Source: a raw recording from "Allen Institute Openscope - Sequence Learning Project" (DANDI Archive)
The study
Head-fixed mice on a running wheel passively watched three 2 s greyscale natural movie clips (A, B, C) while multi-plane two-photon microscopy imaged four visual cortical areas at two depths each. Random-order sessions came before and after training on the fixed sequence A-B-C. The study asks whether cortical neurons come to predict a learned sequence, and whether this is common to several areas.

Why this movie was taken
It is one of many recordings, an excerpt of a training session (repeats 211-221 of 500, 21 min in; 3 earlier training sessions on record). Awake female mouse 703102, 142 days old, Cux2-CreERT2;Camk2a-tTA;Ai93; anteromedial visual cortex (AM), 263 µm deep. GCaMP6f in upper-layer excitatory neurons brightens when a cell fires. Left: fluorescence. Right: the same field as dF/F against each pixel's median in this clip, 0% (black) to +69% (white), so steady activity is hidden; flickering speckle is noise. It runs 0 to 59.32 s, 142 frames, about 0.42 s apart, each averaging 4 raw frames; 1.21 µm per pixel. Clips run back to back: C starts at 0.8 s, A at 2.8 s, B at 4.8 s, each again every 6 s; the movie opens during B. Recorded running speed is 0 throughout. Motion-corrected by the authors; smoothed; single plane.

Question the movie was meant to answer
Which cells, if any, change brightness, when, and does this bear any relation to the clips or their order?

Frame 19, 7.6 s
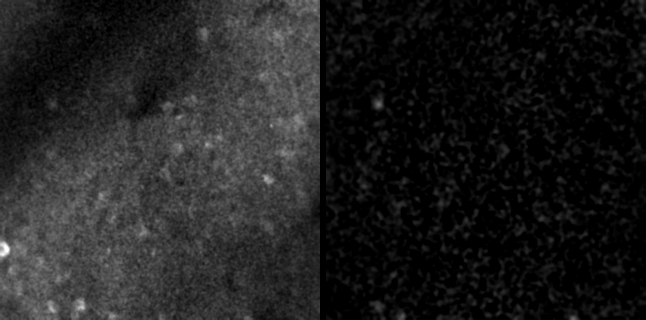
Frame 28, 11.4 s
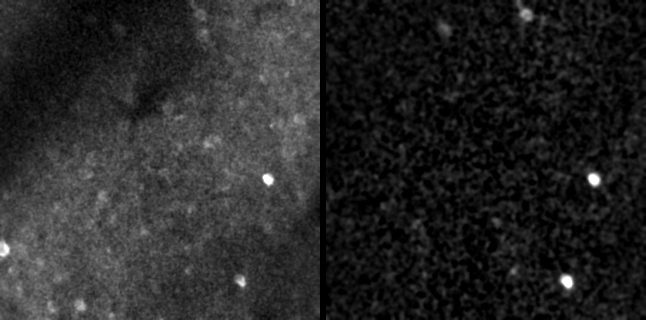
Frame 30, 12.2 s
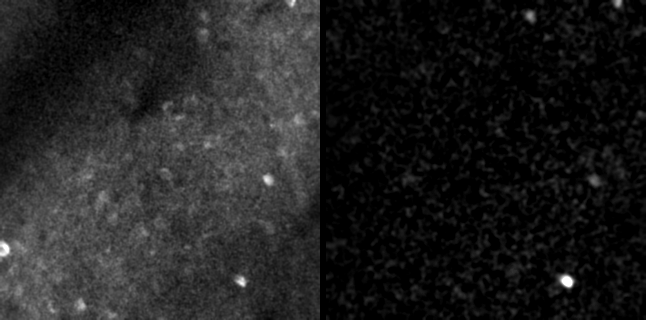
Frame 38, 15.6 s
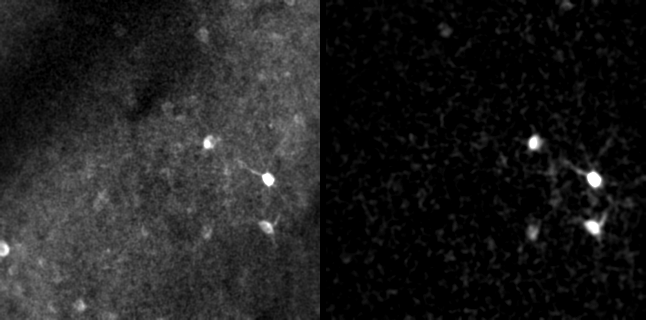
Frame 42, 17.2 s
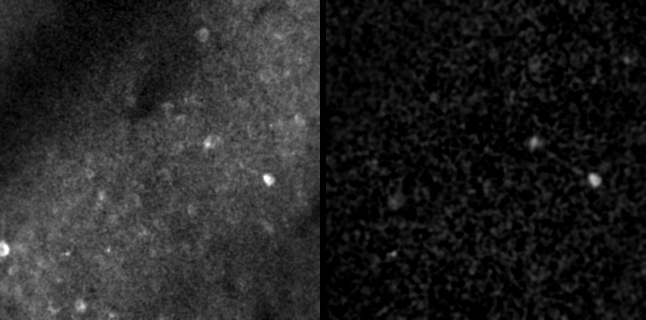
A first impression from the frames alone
The leading neuron may start firing at a fixed moment just before A; its apparent jitter may only be frame sampling. Frames and notes: the leader is raised in pre-A frames at 2.5, 14.7, 20.6 and 38.7 s, and near baseline 0.3 s or more before A. The 6 s cycle is not a whole number of 0.42 s frames, so the sampled phase slides from cycle to cycle. Among cycles in which the leader fired, those with a frame less than about 0.3 s before A all show it raised; the others had no usable frame in that window. This suggests one consistent onset just before A, not variable anticipation. The frame at 2.5 s is the most telling, because at most a short piece of A could fall in its average. The notes report that the cell did not fire around A, even after C, in a random-order clip a week later, which makes sequence dependence possible. A response to C's last images followed by a week's drift fits equally well.

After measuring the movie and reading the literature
Neuron's early signal clusters at the clip change
A visual-cortex neuron that seemed to anticipate a film clip by varying amounts actually starts within about a tenth of a second of the same moment in the seven strong cycles out of ten, right around the change from clip C to clip A, and more likely reacts to the end of clip C than predicts clip A, though that cause was not settled.

Two untested points come first: the record does not say whether a time label marks the start or middle of each 0.42 s average, and no pre-training random session was available. The cause of this cell's firing is therefore inferred.

What is seen: two neighbouring neurons in area AM light up around the change from clip C to clip A, one leading. The leader fires strongly in 7 of 10 changes. Because the 6 s cycle is not a whole number of frames, the frame before A shifts by about 0.1 s per cycle. The leader's signal follows that shift: nothing at -0.39 or -0.31 s, 16-36% from -0.30 to -0.19 s, about 56% at -0.09 s. All 6 cycles that fired and had a frame in the last 0.3 s show it raised. Averaging thus produces much of the apparent variation in lead.

It does not clearly produce all of it. Simulated events with no jitter scatter by 0.03 s; the real ones scatter by 0.09 s, which suggests jitter of 0.05-0.10 s or varying burst shape. 'Consistent to about 0.1 s' is supported; 'one exact moment' is not. The onset lies between -0.15 and +0.03 s by assumed firing duration, or 0.21 s earlier if labels mark the middle. With a published AM-PM latency of 91 ms, most of that range points to late C.

The same field was found in two other sessions. On day 136 the common onset was nearly the same, in 6 strong cycles of 10, though that session also had early or off-time activity, such as 22-25% well before one A and 39% during B. In random order on day 149 the follower answered 7 of 7 A's whatever came before, and the leader 0 of 7. The first reader's note that the leader stayed silent after C is not right: its soma lit weakly at 2 of 10 C endings, before C and before grey, against 0 of 20 other transitions. The mean signal favours C endings (p 0.009-0.053 over five windows), but the count alone does not reach significance (p 0.10), and 8 of 10 C endings, including both C-to-A changes, were silent.

The best reading, at about 60%, is a visual response to the end of C whose strength was low by day 149. The nearest known result is time-locked movie episodes with unstable gain in V1. Learned anticipation stays at about 12%; activity just before learned transitions is known in a V1 population. What is new is only the sub-frame timing of one cell. Raw-rate onsets over 500 repeats and pre-training C endings would decide.

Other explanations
1. Learned, order-dependent anticipation of A: about 12%. For: onset at or before A in most fits; strong only in the fixed order (7 of 10 and 6 of 10 cycles against weak events at 2 of 10 C endings). Against: no earlier onset on day 142 than day 136; both random events preceded C or grey. Only these two training days were compared; no naive session.
2. Response to the C-to-A change or sequence context without prediction: about 12%. For: same order dependence. Against: 0 of 2 random C->A changes, and the two events at C->C and C->grey.
3. Fast response to A's first images: about 10%. For: with start-of-average labels and brief firing the onset can be +0.03 s (bootstrap to +0.11). Against: 0 of 7 random A's, where the follower answered 7 of 7 (22-59%).
4. Truly variable anticipation with wide jitter: about 5%. Jitter of 0.2 s fits poorly in the main clip (p 0.02-0.03); 0.15 s is not excluded.
5. Artefact (movement, neighbour, background): about 1%. Averaging and excerpting do create the apparent variation in lead, and averaging can place signal from after A in a frame labelled before A; they do not create the event.

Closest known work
Nearest: PMC8397750 (opened, passages): V1 layer 2/3 cells answer a repeated movie in episodes precise in time but unstable in gain across weeks. Same: time-locked episode, weaker after a week. Differs: V1, no change of clip order.
PMC10619982 (opened, passages): movie-fields in AM-PM, latency to movie frames 91 ms. Same area; differs: spikes, no learned clip order.
PMC8397766 (opened, passages): V1 movie responses gain and lose peaks over weeks. Differs: no order test.
PMC10849505 (opened, passages): after ABCD training more V1 cells peak at stimulus onset or immediately before the next transition. Same: activity near a learned transition. Differs: V1 population with a before-after comparison; here one AM cell.
PMC13496207 (opened, passages): prestimulus ramping in passive mice, present in naive animals and not prediction. Differs: slow ramps in grey gaps.
Left as new: only the sub-frame timing of this one cell.

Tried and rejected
Label calibration from clip-locked background: cross-validated R2 was 0.75 (main) and 0.88 (day 136) in fixed order but 0.14 or less in the two random-order movies, and no offset could be chosen; it may be neuropil rather than screen light. Free rise-decay fit was degenerate, so fixed firing durations were used. Random-order crossing at 39.97 s is another cell's dendrite; results are similar with and without it. Field-wide onsets: 18 of 48 cells phase-locked in the main clip, spread over the cycle, several near the C-A change, so the leader is not alone. My first draft called the onset fixed; the simulation narrowed that to about 0.1 s.

